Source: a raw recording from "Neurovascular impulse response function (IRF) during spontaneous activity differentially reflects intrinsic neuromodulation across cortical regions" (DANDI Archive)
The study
The authors image spontaneous activity across the dorsal cortex of awake, head-fixed mice and ask whether the coupling between neuronal activity and haemodynamics depends on neuromodulation. Pupil, whisking and body movement track arousal.

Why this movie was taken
It is one of several control recordings with a mutant GRAB-NE sensor designed not to respond to norepinephrine. Female C57BL/6 mouse, windows over both hemispheres, anterior up, no stimulus. Left panel: mutant GRAB-NE fluorescence (-3 to +4% dF/F), corrected for haemoglobin absorption; vessel artefacts can remain. Right panel: same field, total haemoglobin (blood volume; -3.5 to +4.7 uM); dilating vessels brighten. Brightness is change from each pixel's clip median, so steady differences are removed. Calcium is not shown. 181 frames cover 54 s, 0.3 s apart; every second frame is interpolated. Smoothed; motion and bleaching not corrected by the clip makers; single cells not resolved; no scale; possibly rotated or mirrored. Pupil was widest at about 2-8 s (77-82%, median 69), whisking strongest at 0-6 s, movement peaked at 4-6 s with a smaller rise at 12-16 s. The excerpt was not chosen for its content.

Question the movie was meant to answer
How do the mutant sensor's signal and blood volume vary over cortex and vessels at rest, and do they change with pupil or movement?

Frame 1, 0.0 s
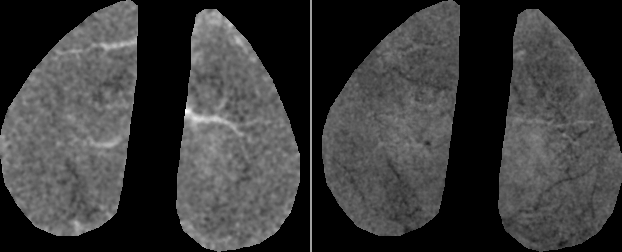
The dorsal cortex of an awake mouse draws its blood from surface arterioles that branch and dive into the tissue, and from veins that drain it. Active neurons and astrocytes normally relax arteriolar smooth muscle, so local blood volume rises a second or two later. Locus coeruleus axons spread through the same cortex and release norepinephrine with arousal. In other work, norepinephrine modulates neurons and astrocytes and can constrict arterioles through alpha-adrenergic receptors. This mutant GRAB-NE should not report norepinephrine, so any fluorescence change that follows arousal must come from something else: residual haemoglobin absorption, tissue movement or intrinsic fluorescence.

The animal is already whisking, so the cortex is entering an aroused episode. Sensor fluorescence across the parenchyma is close to its clip median, but it is clearly raised along a few branching vessels reaching the medial window edges. That confinement to vessels suggests imperfect absorption correction or vessel displacement rather than transmitter. Total haemoglobin lies about 0.7 uM below its median, fairly evenly over both hemispheres (frontal, central-medial and posterior tissue all 0.6-1.0 uM low), with some posterior vessels slightly darker. Blood volume is therefore modestly low everywhere, and no region has begun to dilate.

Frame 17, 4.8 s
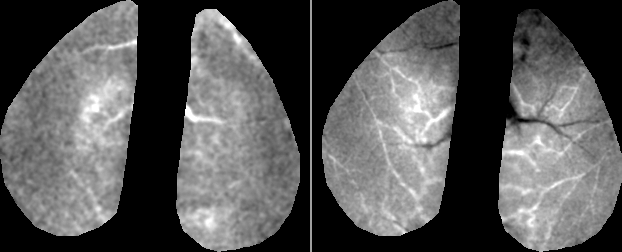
The cortical vasculature answers the arousal episode in two opposing ways. From 1.2 to 3.0 s total haemoglobin rises over both hemispheres, by about 2 uM in central-medial tissue, and the medial veins fill most, reaching almost 4 uM above median on one side. By 3.6 s those veins collapse to at least 3.5 uM below median along trees converging on the midline, probably draining into the sagittal sinus, and stay low at 4.2 s as movement nears its peak. Whole branches darken, favouring blood loss over sideways displacement. In other mice, locomotion evokes just such an early haemoglobin fall in the large draining veins before cortex fills (PMC11931294); raised intracranial pressure squeezing compliant veins is a plausible cause.

By 4.8 s separate fine branches, probably arterioles, brighten in both hemispheres, consistent with smooth muscle relaxation after neuronal activation, while frontal cortex stays low.

Mutant-sensor signal rises over most of the cortex from 3.0 s, reaching about 1.7% by 4.2 s, in frontal tissue that has lost blood and central-medial tissue that has little changed. It is strongest along the veins. A sensor that should not see norepinephrine therefore gives a broad, arousal-timed increase. In other work activity-independent GFP brightens by about 1% at locomotion onset, largely through haemodynamic occlusion (PMC12119086).

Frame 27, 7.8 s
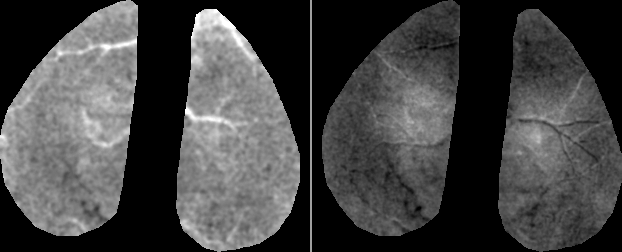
The cortex goes through a brief hyperaemia that ends while the pupil is still wide. By 5.4 s blood volume has surged along arterioles and through central-medial and posterior tissue in both hemispheres, by roughly 3-4 uM, while frontal cortex stays low. At 6.0 s most regions dip and vessels carry strong paired bright and dark edges, so the brain shifted and their contrast is not all filling or emptying. By 6.6-7.2 s central-medial tissue has regained 3-4 uM, but posterior tissue holds only about 1-2 uM, probably because dilation is stronger or longer centrally. The medial veins lose most of their deficit over the same period.

By 7.8 s haemoglobin has dropped by about 2 uM over nearly the whole cortex, and posterior vessels go dark. Active arteriolar constriction, perhaps adrenergic, could contribute, but so widespread a drop within about 0.6 s also suggests a pressure change or movement.

Mutant-sensor signal stays raised by 1-1.8% over nearly the whole cortex. Its medial patches rise and fade with local blood volume, yet frontal tissue is also raised although its blood is low. One error in scaling haemoglobin absorption cannot explain both; regionally varying correction, oxygenation, movement or intrinsic fluorescence may contribute, but norepinephrine binding should not.

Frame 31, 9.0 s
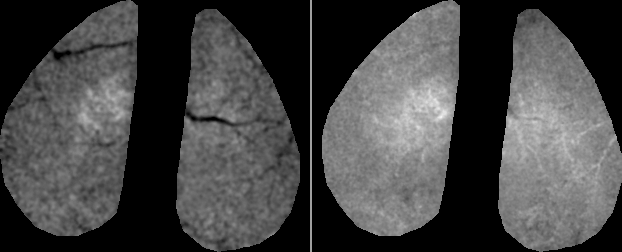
The cortex refills with blood as the pupil leaves its widest phase. Total haemoglobin climbs from its 7.8 s low over both hemispheres, and all but the frontal tissue of one hemisphere is above median by 9.0 s. Central-medial tissue leads and stays highest, strongly on one side, and lateral arterioles in the other hemisphere brighten from 8.4 s. So rapid a recovery makes sustained adrenergic constriction an unlikely sole cause of the dip; a passing pressure or movement effect, superimposed on lasting local dilation, fits better.

Mutant-sensor signal now ends its broad aroused rise. At 8.4 s it is still about 1.1% above median over most of both hemispheres, although the large veins already stand out as dark against tissue; by 9.0 s it has fallen to about 0.4% below median, with only a central-medial patch left raised and the medial vein of one hemisphere 2% low. The cortex-wide increase therefore lasted about 5-6 s and closely matched the wide pupil, in a sensor designed not to respond to norepinephrine. Blood volume moved up and down within that period, so total haemoglobin alone cannot explain it. Blood oxygenation, movement or intrinsic fluorescence probably contributes.

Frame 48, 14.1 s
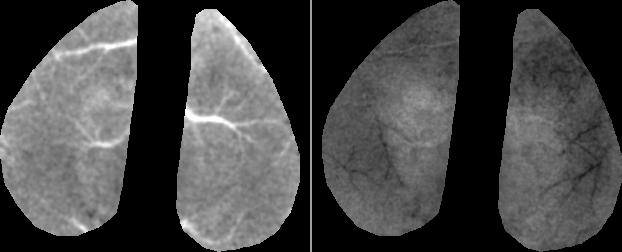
The cortex settles, then goes through a second brief hyperaemia as movement rises again. Blood volume returns to median by 9.6 s and stays close to it through 12.0 s, with only a weak central-medial excess. Arterioles brighten by 12.6 s. By 13.2 s tissue has filled broadly, with central-medial cortex up by 2.5-3.8 uM and more in one hemisphere, probably because smooth muscle relaxes after local neuronal activation.

At 13.8 s the lateral trees darken first, while the medial veins still hold over 2 uM of extra blood; by 14.1 s haemoglobin is below median across most lateral and frontal cortex. These trees converge on the lateral margin, as branches of the middle cerebral artery do, so they are probably arterioles. Their early emptying fits recoil or constriction, with the trigger unknown, though a drop this fast may also include a pressure or movement effect.

The mutant sensor's medial patches appear in both hemispheres at 13.2 s, when veins and frontal cortex are reduced. By 13.8 s the venous signal is strongly raised although the veins remain full, and by 14.1 s the signal is raised over most of the cortex as blood leaves, most in frontal tissue. Changing oxygenation, movement or imperfect correction can produce this second movement-linked rise; norepinephrine binding should not.

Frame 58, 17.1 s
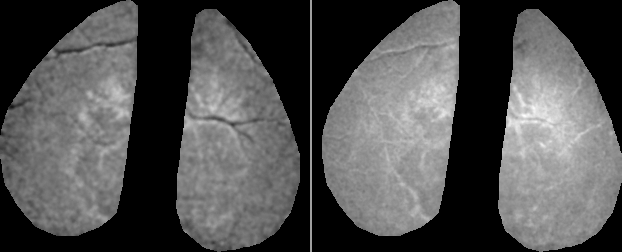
The cortex swings through two more filling waves as the second movement bout ends. Large veins have lost haemoglobin by 14.4-14.7 s, and arterioles and neighbouring tissue are already recovering at 15.0 s while those veins stay low. Central-medial blood volume surges in both hemispheres at 15.6 s, drops widely at 16.2 s, then climbs again by 17.1 s. During the 16.2 s dip the lateral trees darken while central-medial tissue and the medial vein of one hemisphere stay at or slightly above median. Local dilation, probably driven by neurons, may therefore outlast a faster pressure or movement effect there, but the trees themselves do not stay dilated.

The darkened trees still converge on the lateral margin and the large medial vessels on the midline, which supports calling them arterioles and veins even where branches overlap.

The mutant sensor's venous signal reverses from raised to reduced by 15.0 s, before the veins refill. Paired bright and dark vein edges at 16.8 s point to slight displacement. Its medial patches appear with both surges and vanish at 16.2 s, following local blood volume rather than requiring norepinephrine.

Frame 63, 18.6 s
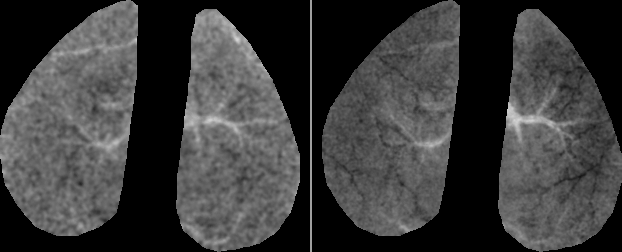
The cortex completes a filling wave in which blood gain is shared by tissue, arterioles and veins, then persists in veins. By 17.4 s central-medial tissue is raised by almost 4 uM in both hemispheres and fine branches are filled, probably through smooth muscle relaxation after neuronal activity. The large medial veins are also more than 4 uM up at 17.4-18.0 s and stay about 2 uM raised at 18.6 s, after surrounding tissue has fallen below median. This fits blood passing downstream, though such speed may also involve pressure.

By 18.6 s the lateral trees that brightened at 17.4 s are dark along the same courses while the medial veins remain full. That separation supports their being arterioles; recoil or constriction is plausible, its trigger unknown.

The mutant sensor's tissue patches fade with local blood volume. Its frontal venous signal reverses from about 2% reduced to slightly raised while that vein loses about 2 uM of haemoglobin, the inverse relation expected if absorption there is undercorrected. Elsewhere tissue signal moves with blood volume, so the remaining error differs by region.

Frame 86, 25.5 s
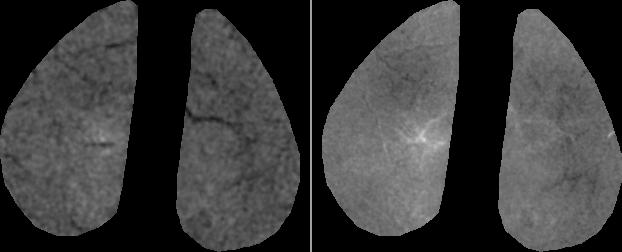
The cortex keeps cycling its blood volume after the second bout, with its broadest filling in this interval during a renewed bout of movement. By 19.8 s tissue is near median and the overfilled veins drain. Blood gain then shifts by region: broad at 21.0 s, confined mainly to medial frontal cortex at 22.2 s while central cortex falls, then widespread at 22.8-23.4 s with lateral and posterior trees filled. Movement over 22-24 s averages 2.9 mV against a resting 1.8, so this surge probably includes a movement or arousal response, while the smaller changes around it occur near resting movement. Blood is low by 24.6 s, then focally raised beside the medial vein of one hemisphere at 25.5 s, which probably reflects local neuronal drive or vasomotion.

At 23.1 s the large medial vein brightens alongside the lateral trees, so shared pressure or systemic filling is as likely here as downstream passage.

The mutant sensor shows a deep venous loss of more than 2% at 22.2 s although venous haemoglobin is only slightly low; more oxygenated venous blood or displacement may contribute. Its faint tissue patches, frontal at 21.0 s and central-medial at 25.5 s, again accompany local blood gain, as expected from imperfect absorption correction rather than norepinephrine sensing.

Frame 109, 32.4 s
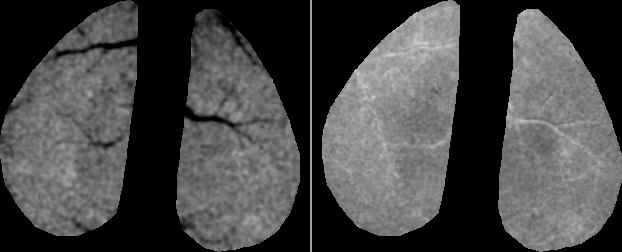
The cortex swings between near-global filling and emptying while central-medial tissue often lags. The focal hyperaemia fades by 26.7 s, and central-medial blood volume is about 1 uM low in both hemispheres until 28.2 s, perhaps through lower neuronal drive or arteriolar recoil. The medial vein of one hemisphere then loses about 2 uM just before veins and lateral-posterior trees fill together at 28.8 s. Movement over 28-30 s rises to 3.0 mV against a resting 1.8, so this repeats the earlier vein-dip-then-filling response.

The main later event is a collapse. At 31.2 s the posterior tree and central-medial tissue darken while the medial vein stays near median; by 31.8 s the medial veins have emptied by more than 3 uM and central-medial tissue by about 2.5 uM in both hemispheres. All regions are back above median by 32.4 s. Arteriolar recoil may come first, but so fast a rebound suggests pressure or movement too.

The mutant sensor's venous signal is raised at 31.2 s, then deeply reduced both at 31.8 s with empty veins and at 32.4 s with refilled ones, so total haemoglobin alone cannot set it. Central-medial tissue signal falls by almost 2% with its blood at 31.8 s, but signal also falls broadly during the 28.8 s filling.

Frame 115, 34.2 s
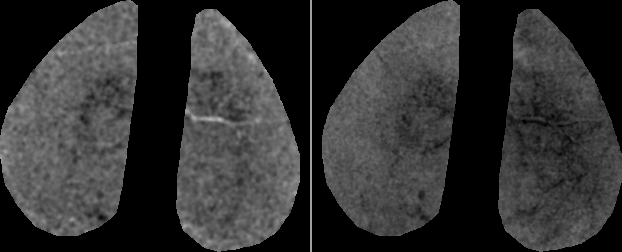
The cortex empties of blood within about 1.2 s, and the arteriolar side seems to lead. At 33.0 s blood volume is still about 1 uM raised everywhere, including the posterior tree and the round central-medial patch that lagged earlier. By 33.6 s that tree, probably arteriolar, has fallen to about 0.9 uM below median with the surrounding tissue, while the large medial vein is still near median. This repeats the order seen at 31.2 s and fits arteriolar recoil or constriction ahead of venous drainage, though the speed still suggests a pressure component. By 34.2 s central-medial and posterior tissue are lowest in both hemispheres, more widely in one, and the veins have followed. Paired bright and dark edges along the medial vein point to slight displacement, so that vein's darkening is not purely blood loss.

The mutant sensor's venous signal rises from reduced to raised by 33.6 s, before those veins empty. Bilateral medial patches then fall with local blood volume, so even a symmetrical, regional signal need not mean norepinephrine.

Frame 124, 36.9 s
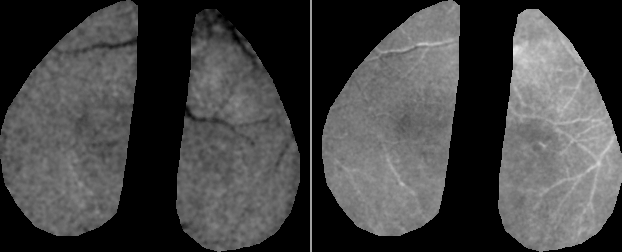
Most of the cortex refills in two steps while central-medial tissue stays relatively depleted in both hemispheres, probably because its arterioles keep more tone under weaker neuronal drive. Blood volume rebounds broadly by 34.8 s, holds to about 35.4 s, then dips again by 36.0 s, most strongly in that same region. By 36.9 s the lateral-posterior trees and large veins have filled together and one medial frontal area is high. Such joint filling favours a shared pressure or systemic influence over downstream passage, although alternate interpolated frames hide any order finer than about 0.6 s. At 36.6 s vessels in both hemispheres carry paired bright and dark edges, so the brain shifted slightly and their sudden contrast is not all dilation.

The mutant sensor's venous signal turns from raised to reduced by 34.8 s with the medial vein still low in haemoglobin, rises in that vein at 36.0 s, then falls deeply as the veins fill. Oxygenation and displacement remain likely causes. The frontal tissue signal again accompanies local blood gain.

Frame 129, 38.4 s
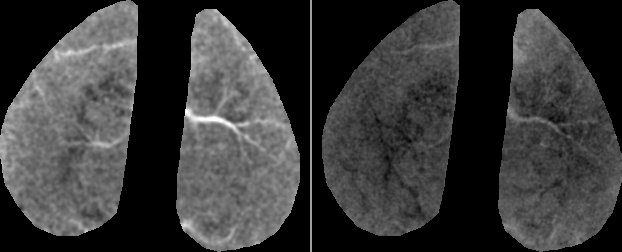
The cortex reaches peak filling and then empties within about 1.2 s, with arterial-side vessels and tissue losing blood before the large veins. At 37.2 s the lateral-posterior trees, medial vein and fine branches fill together, most strongly in one hemisphere, while tissue behind that vein stays relatively low. By 38.1 s the trees fade, and by 38.4 s posterior branches in both hemispheres are dark and tissue in front of the vein is lowest, yet the vein itself remains slightly raised. This third such sequence, after 31.2 and 34.2 s, strengthens the case that the trees are arterioles that recoil or constrict before the veins drain. The bilateral speed still suggests a shared pressure or systemic component.

The mutant sensor shows bilateral medial patches rising at the peak, then becoming dark where tissue blood falls, although wider tissue signal increases as blood leaves. The medial vein turns from reduced to raised by 37.8 s while still full, so changing oxygenation or displacement remains likelier than volume alone. The paired patches mimic regional transmitter release in a sensor that should not detect it.

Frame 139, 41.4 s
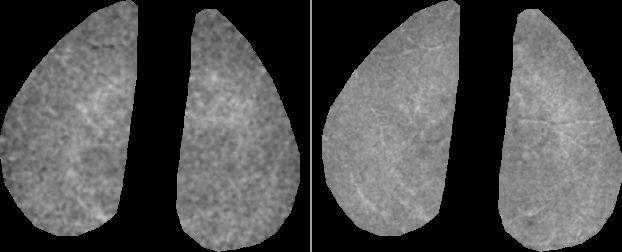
The cortex finishes emptying, then its medial veins collapse again during a further bout of movement. By 39.0 s the medial veins have followed the trees below median, completing the arteriole-before-vein order, and an arc of central-medial tissue is low. Lateral and frontal cortex refill first; central-medial tissue lags in both hemispheres, probably because its arterioles keep more tone. By 40.8 s the medial veins and their tributaries are more than 3 uM depleted, while lateral tissue stays near median. Movement averages 3.4 mV over 40-42 s, close to the second bout, and this selective, bilateral venous loss resembles 3.6-4.2 s. It matches the early venous haemoglobin fall reported with locomotion in other mice (PMC11931294) and fits squeezing of compliant veins by a pressure rise. Faint paired edges on lateral branches show some displacement as well. By 41.4 s the veins are back above median and central-medial tissue has filled by more than 1 uM, so the squeeze was brief and was followed by filling.

The mutant sensor's tissue arc darkens and later brightens with local blood. Its venous signal is reduced at 39.6 s but flares to about 3.5% in one medial vein at 40.8 s, with venous haemoglobin low both times, so oxygenation or displacement must contribute.

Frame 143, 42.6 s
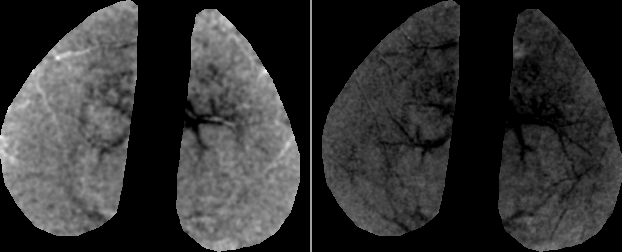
The cortex empties of blood in both hemispheres within about 0.6 s. At 42.0 s the large medial vein still holds about 1 uM of extra blood while the posterior-lateral tree has begun to darken. By 42.6 s both are deeply depleted, the medial veins by more than 3 uM, with central-medial tissue around them among the lowest. The early tree again fits arteriolar recoil or constriction, but a bilateral loss this fast and broad suggests a shared pressure change or movement effect as well; movement is still above rest, averaging 2.7 mV over 42-44 s. The tree's branches converge on a trunk at the lateral margin and the medial vessel's on the midline, so the two systems are probably arteriolar and venous, even though their fine branches approach each other. The order within the collapse itself is not resolved.

The mutant sensor's signal falls in central-medial tissue and the medial vessels as they lose haemoglobin, but rises in lateral and frontal tissue. The medial vessel is also raised at 42.0 s while filled, opposite to the early flares during blood loss. Regionally varying absorption errors, oxygenation or displacement could produce this; norepinephrine should not.

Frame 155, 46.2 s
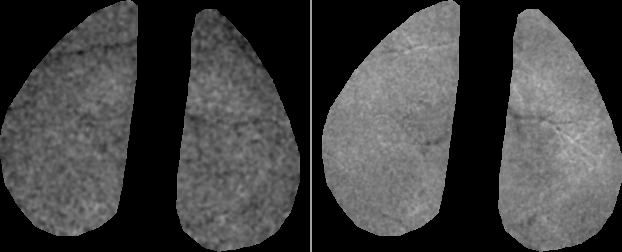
The medial vessels collapse and recover again, far faster than arteriolar tone usually changes. After the 42.6 s low, blood volume is back near median by 43.2 s, which argues against arteriolar constriction as that collapse's main cause. A slower decline follows: posterior branches darken by about 1.4 uM at 44.4 s, and central-medial tissue remains low mainly in one hemisphere at 45.0 s, perhaps through weaker local drive. At 45.6 s the medial trees and nearby tissue in both hemispheres suddenly go very dark, the veins by at least 3.5 uM, while lateral tissue is largely spared. This fits pressure squeezing compliant veins, with movement modestly above rest over 44-46 s, though a brief movement error remains possible. By 46.2 s tissue is above median and fine lateral branches are raised in one hemisphere, suggesting refilling or dilation; the medial veins have returned close to median.

The mutant sensor's signal plunges by about 3% in the same vessels at 45.6 s, opposite to its flare at 40.8 s. At 46.2 s central-medial signal has recovered with its blood, while frontal and lateral signal remains low. Shared correction or movement errors are likelier causes than norepinephrine.

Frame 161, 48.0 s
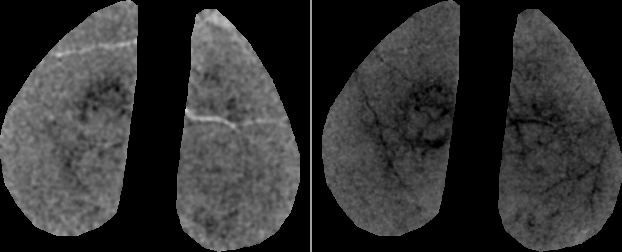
The cortex drains over about 1.5-1.8 s, slower than the 45.6 s collapse and reaching lateral tissue too. Filled lateral branches fade by 46.8-47.1 s, central-medial tissue darkens by 47.4 s, and by 48.0 s branching trees in both hemispheres are deeply depleted. A progressive loss along whole trees fits arteriolar recoil or constriction after the preceding filling, though neither its trigger nor a pressure contribution can be told; no movement bout is listed here. The medial vessel and its branch are low before the posterior-lateral tree darkens, so the tree-before-vein order I stressed earlier is not consistent.

The mutant sensor brightens along the frontal and medial vessels by 46.8 s, while the frontal one still holds extra blood, so volume loss does not start it. The darkest haemoglobin trees mostly do not flare, suggesting arterioles, with oxygenation-sensitive veins giving the flare. Bilateral medial tissue patches darken with local blood loss while lateral signal stays higher, again tracking haemodynamics rather than norepinephrine.

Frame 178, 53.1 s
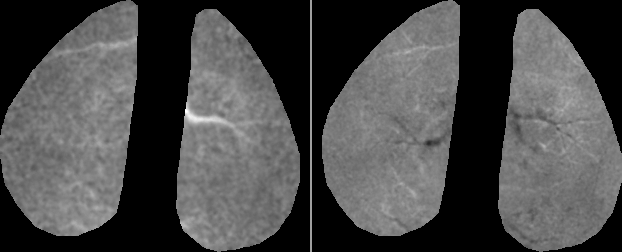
The cortex refills unevenly: frontal and lateral tissue recover first, while central-medial tissue enters a longer, local low in both hemispheres. By 49.2 s total haemoglobin is slightly above median and the lateral trees have lost their darkness, though the medial veins remain about 1 uM low. Central-medial tissue then darkens by 1-2 uM from 50.4 to 52.2 s, with a partial rebound at 51.6 s, while frontal and lateral tissue lose less or stay near median. That recurrence and confinement fit raised arteriolar tone, probably from weaker local neuronal drive, better than a global pressure change. At 52.8 s this tissue has returned to median, but the medial veins and their tributaries are still 2 uM or more depleted and stand out in both hemispheres. That selective loss resembles the venous collapse at 40.8 s and again fits compliant veins being squeezed, or refilling late.

The mutant sensor darkens in the same central-medial patches, then recovers with their blood. By 52.8 s it is raised across most of the cortex and flares most in one depleted medial vein and less in the other and in the filled frontal vessel, so flare size does not follow venous blood loss. Oxygenation or displacement remains likelier than norepinephrine.

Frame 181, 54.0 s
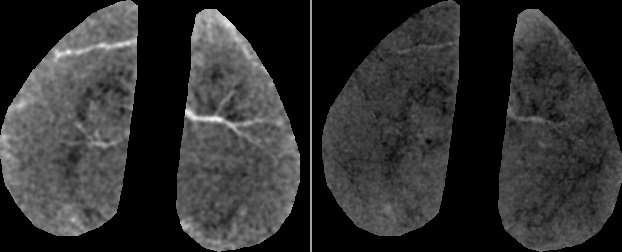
The cortex fills briefly and then empties in both hemispheres within about 0.6 s. By 53.4 s the depleted medial veins have refilled to 1-2 uM above median and tissue and fine branches hold about 1 uM of extra blood. The sequence of venous depletion then shared filling resembles those around 3-5 s and 40.8-41.4 s, and movement and whisking are again somewhat above rest over 52-54 s. By 54.0 s tissue is about 2 uM below median in central-medial cortex and the posterior-lateral tree is dark, while the medial vein of one hemisphere stands out as less depleted than its surroundings. That again fits arteriolar recoil ahead of venous drainage, but so fast a bilateral loss suggests a pressure or movement component.

The mutant sensor's medial vessel signal dims during filling, then flares along whole branches while that vein keeps more blood than nearby tissue, favouring oxygenation or displacement over volume alone. Medial tissue signal brightens slightly, then darkens with local blood in both hemispheres, while frontal signal rises: a regional, fast pattern that imitates transmitter release without requiring norepinephrine.

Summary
Dorsal cortex adjusts its blood volume through arteriolar muscle tone, which is normally set by local neurons, astrocytes and neuromodulators, while compliant veins drain it and yield to pressure. Here, total haemoglobin was slightly low at 0 s and the medial veins filled by 3.0 s, collapsed at 3.6-4.2 s as movement approached its peak, and were followed by a surge in arterioles and central-medial tissue at 5.4 s. The second bout brought surges at 13.2, 15.6 and 17.4 s. Later fillings at 22.8-23.4, 28.8, 37.2 and 41.4 s fell in periods of raised movement, while collapses at 31.8, 34.2, 48.0 and 54.0 s did not consistently do so. Selective venous losses recurred at 40.8, 45.6 and 52.8 s. Trees converging on the lateral margin are probably arterioles, and vessels converging on the midline veins; the former often emptied first, but not always. Central-medial cortex was relatively filled until about 18 s and relatively depleted after about 24 s. The mutant sensor rose by 1-1.8% across nearly the whole cortex between 3.6 and 8.4 s, then ended below median at 9.0 s.

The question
Partly answered. The mutant sensor's signal did vary with arousal in this clip: its cortex-wide mean, in 2 s steps, followed pupil size closely (r about 0.84), though mostly through the first episode (0.46 without the first 10 s). Three other mutant-sensor clips, one from this mouse, also gave positive correlations with pupil (0.46-0.85). The signal varies most along large vessels. In central-medial tissue it moves with local blood volume, whereas in frontal cortex and the lateral rim it usually moves against it, so no single haemoglobin-scaling error explains it. Blood volume swings tended to be larger when movement was larger (r about 0.56, and 0.37 without the first 10 s), but mean blood volume followed movement and pupil only weakly (about 0.4). Clips this short cannot establish significance or lag. A fast, widespread, pupil-linked rise is therefore not by itself proof of norepinephrine release, and its effect on vessels is untested here.

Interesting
First, a sensor built to ignore norepinephrine brightened across frontal cortex that had lost blood and central-medial cortex that had gained it, for as long as the pupil was wide. Regionally uneven absorption correction, oxygenation, movement or intrinsic fluorescence could contribute; activity-independent GFP also brightens at locomotion onset in other mice (PMC12119086). I am fairly sure of the pattern, not of its cause. Separate oxy- and deoxyhaemoglobin maps, motion correction and an inert fluorophore would test it.

Second, medial veins collapse and recover within about a second, often in periods of raised movement and just before the cortex fills (3.6, 40.8, 52.8 s). In other mice locomotion evokes an early haemoglobin fall in large draining veins (PMC11931294). Pressure squeezing veins is plausible, but displacement contributes at some times, clearly at 6.0 and 36.6 s, and 0.6 s sampling may alias breathing. Confidence is moderate. Intracranial pressure and respiration recordings with two-photon vein diameters would help.

Third, central-medial cortex shifts from relatively filled to repeatedly depleted in both hemispheres. This might reflect state-dependent neuronal drive or arteriolar tone. I am fairly sure of the pattern in this clip and unsure of its mechanism. Calcium imaging across many bouts, with adrenergic blockade, would test it.

